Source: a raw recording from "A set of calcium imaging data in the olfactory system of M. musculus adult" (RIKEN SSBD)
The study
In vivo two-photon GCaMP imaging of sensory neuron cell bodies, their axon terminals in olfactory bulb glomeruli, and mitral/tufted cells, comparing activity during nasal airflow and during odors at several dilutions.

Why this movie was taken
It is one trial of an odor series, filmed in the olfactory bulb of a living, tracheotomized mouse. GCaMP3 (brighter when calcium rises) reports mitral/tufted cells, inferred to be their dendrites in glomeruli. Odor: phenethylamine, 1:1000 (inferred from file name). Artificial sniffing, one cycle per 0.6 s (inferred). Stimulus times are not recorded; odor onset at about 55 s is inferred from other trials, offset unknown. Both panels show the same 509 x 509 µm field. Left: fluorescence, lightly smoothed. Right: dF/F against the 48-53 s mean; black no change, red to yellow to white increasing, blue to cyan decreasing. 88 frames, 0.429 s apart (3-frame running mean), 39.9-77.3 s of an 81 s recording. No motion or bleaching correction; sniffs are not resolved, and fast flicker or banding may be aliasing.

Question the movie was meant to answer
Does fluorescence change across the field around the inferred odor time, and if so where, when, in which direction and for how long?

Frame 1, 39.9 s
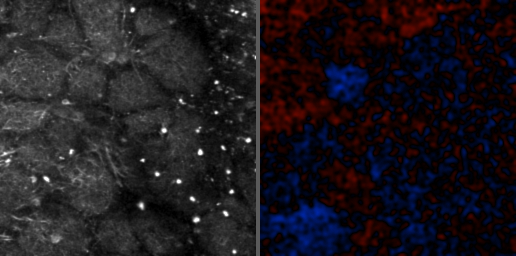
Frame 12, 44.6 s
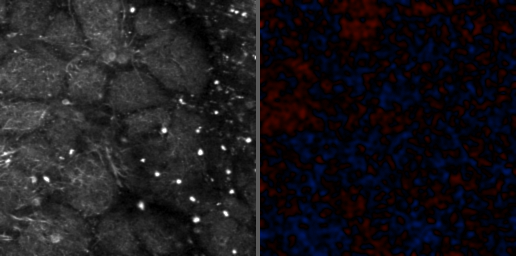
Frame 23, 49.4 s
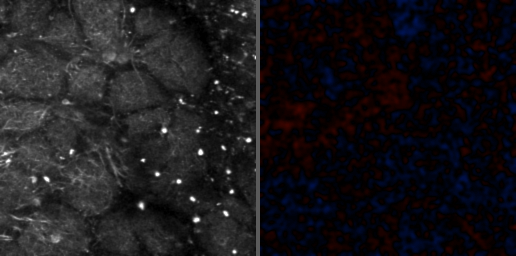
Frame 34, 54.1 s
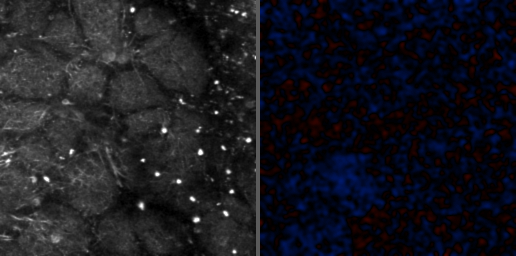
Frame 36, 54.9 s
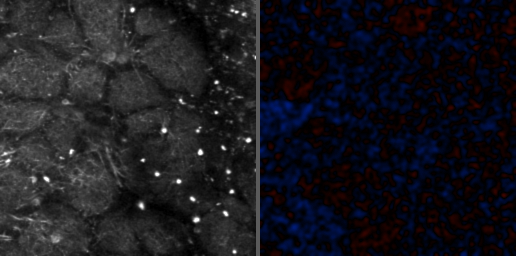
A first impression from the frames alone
The first frame resembles a weak copy of the pattern that remains after the odor. Frames: at 39.9 s the compact glomerulus and lower-left corner territory are the clearest decreases, and the elongated and upper-left territories are among those above reference. At 71-77 s the same regions have the same signs, but more strongly. The elongated tuft then drifts down toward reference over the next several seconds and the compact one returns partly slowly. Inference: 39.9 s could be the tail of an earlier stimulus or airflow change in the unseen first half of the recording, or the network could have a preferred state that recurs spontaneously. Against a slow tail, the corner territory recovers by 40.8 s, so sniff-locked flicker may explain part of the match.

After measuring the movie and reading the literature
First-frame resemblance comes from frame averaging and sniffing
The faint pattern at the start of the movie, which looks like the pattern left after the odor, is mostly one ordinary moment of a sniff-rate rhythm that averaging failed to smooth out because it sits at the very edge of the clip.

The olfactory bulb is driven by airflow even without odor: its output cells brighten and dim once per sniff, with timing that differs between glomeruli. This movie samples that rhythm too slowly to show it (0.6 s cycle, inferred; 0.429 s frames), and a 3-frame running mean hides most of what remains. Nothing before 39.9 s and no sniff trace is available, so an earlier event cannot be tested directly.

The signs the reader named are correct, 4 of 4. Frame 1 also correlates positively with the post-odor map in 3 of 3 movies (0.45, 0.64, 0.55) and has the largest projection on it of any pre-odor frame. But by correlation it ranks only 6th, 3rd and 8th of 35. It stands out by strength: its spread across glomeruli is about twice that of other frames.

The excerpting and averaging can produce that strength. In 3 of 3 movies the pixel noise of frame 1 fits a running mean in which the first raw frame was counted twice, and the last frame shows the same excess. Such a frame should pass a 0.6 s rhythm 3.5 times more strongly than a normal one.

I tested this by prediction. A 1.667 Hz oscillation plus linear trend, fitted to frames that share no raw data with frame 1, predicts its non-trend part in 3 of 3 movies (r = 0.86, 0.86, 0.81; frame-order shuffle p about 0.001 or less). Swapping fits between main and trial 9 works (0.89, 0.92), but swapping either with trial 8, which is at another phase, fails (-0.11 to 0.04). The last frame, the other padded edge, is predicted too (0.87, 0.83, 0.70). This shows periodicity at the expected sniff period; that sniffing causes it is inferred.

Several measurements go the other way. The compact glomerulus in main is about twice as low as predicted. The prediction weakens with a curved baseline, and the frequency is not uniquely identified in main. In trials 8 and 9, but not in main, the first 6 s also resemble the post-odor map (block r 0.40-0.69 against 0.20 or less), so a weak carry-over or baseline drift may contribute. The sniff map itself overlaps the post-odor map, up to 0.64-0.78 at its best phase and equally negative at the opposite one. That explains why a sniff snapshot can look like a weak copy; it is not evidence of a preferred state.

Odor-free sniff-locking of these cells is established (PMC7378796) and probably the theme of the likely source, Iwata et al. 2017, which I could not read. For these three trials of one field, the resemblance is mainly an averaging-edge artefact exposing ordinary sniff-rate activity, about 82% likely, and of low interest.

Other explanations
1) Tail of an earlier stimulus, trial or airflow change. As main cause about 0.08; as a minor contributor not excluded. For: in _8 and _9 the first two 3 s blocks correlate 0.67, 0.69 and 0.46, 0.40 with the post map, and their early maps resemble each other (0.63); elongated drifts from about +6% (main) and +8% (_8) to 0; residual compact deficit in main. Against: main blocks correlate only 0.02-0.20; main's early map does not match the others (0.07, -0.01); compact is positive early in _8 and _9, opposite to the post-odor sign; main's corner is back near 0 by 40.8 s; elongated in _9 is only about +1%.
2) Preferred state recurring spontaneously. About 0.05. For: the sniff-fitted part of frame 1 correlates 0.44-0.57 with the post map in 3 of 3, and the fitted sniff map reaches 0.64-0.78 at its best phase, so the two maps share structure. Against: r is at least 0.4 over about 30% of phases and equally negative over the opposite ones; main frame 28 is -0.75. That is a cycle passing through, not a preferred state. Three movies are too few, and two share phase, so chance phase is not excluded.
3) Bleaching, focus or z drift. About 0.04 as main cause, a possible part of the slow component. Against: the frame-1 excess fades within two frames.
4) Shot noise alone. About 0.01: ROI spread of 5-7% and coherent outlines.

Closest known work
Nearest opened: PMC7378796 (passages read). OSNs, mitral and tufted cells lock to the sniff rhythm without odor in anesthetized mice (GCaMP6f, 30 Hz), and it cites Iwata 2017 for sniff-locking in population calcium signals. Same: odor-free fluctuation at the sniff rate with varied phase. Different: sniff measured, no comparison with a post-odor map, no averaging edge. Left as new: nothing biological that is shown here; only the partial overlap of sniff map and post-odor map is unaddressed in the passages read.
PMC6597857 (not opened, abstract opening): artificial inhalation and two-photon imaging of inhalation-linked dynamics across bulb cell types; odorant inhalation rather than pre-odor flicker.
PMC4585128 (opened by keyword only, no match): M/T GCaMP2 and prolonged odor.

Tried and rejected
Two-frame or ordinary edge average: rejected in favour of double-counting. Other baselines: match persists, not the best. Sinusoid fits from frame 2 set aside because frames 2-3 share raw data with frame 1; refitted from frames 4 and 6. Second harmonic adds little. Quadratic trend weakens the prediction. Deconvolution to raw frames is ill-conditioned (smallest singular value 0.007), support only: frame 1 is then 13th, 10th and 3rd of 35. Frame-order shuffle, swapping fits between movies, and the last-frame test all came out for the edge account. Positive control: post-odor maps match between trials at r >= 0.995. Not available: 0-39.9 s, sniff trace, unaveraged frames.

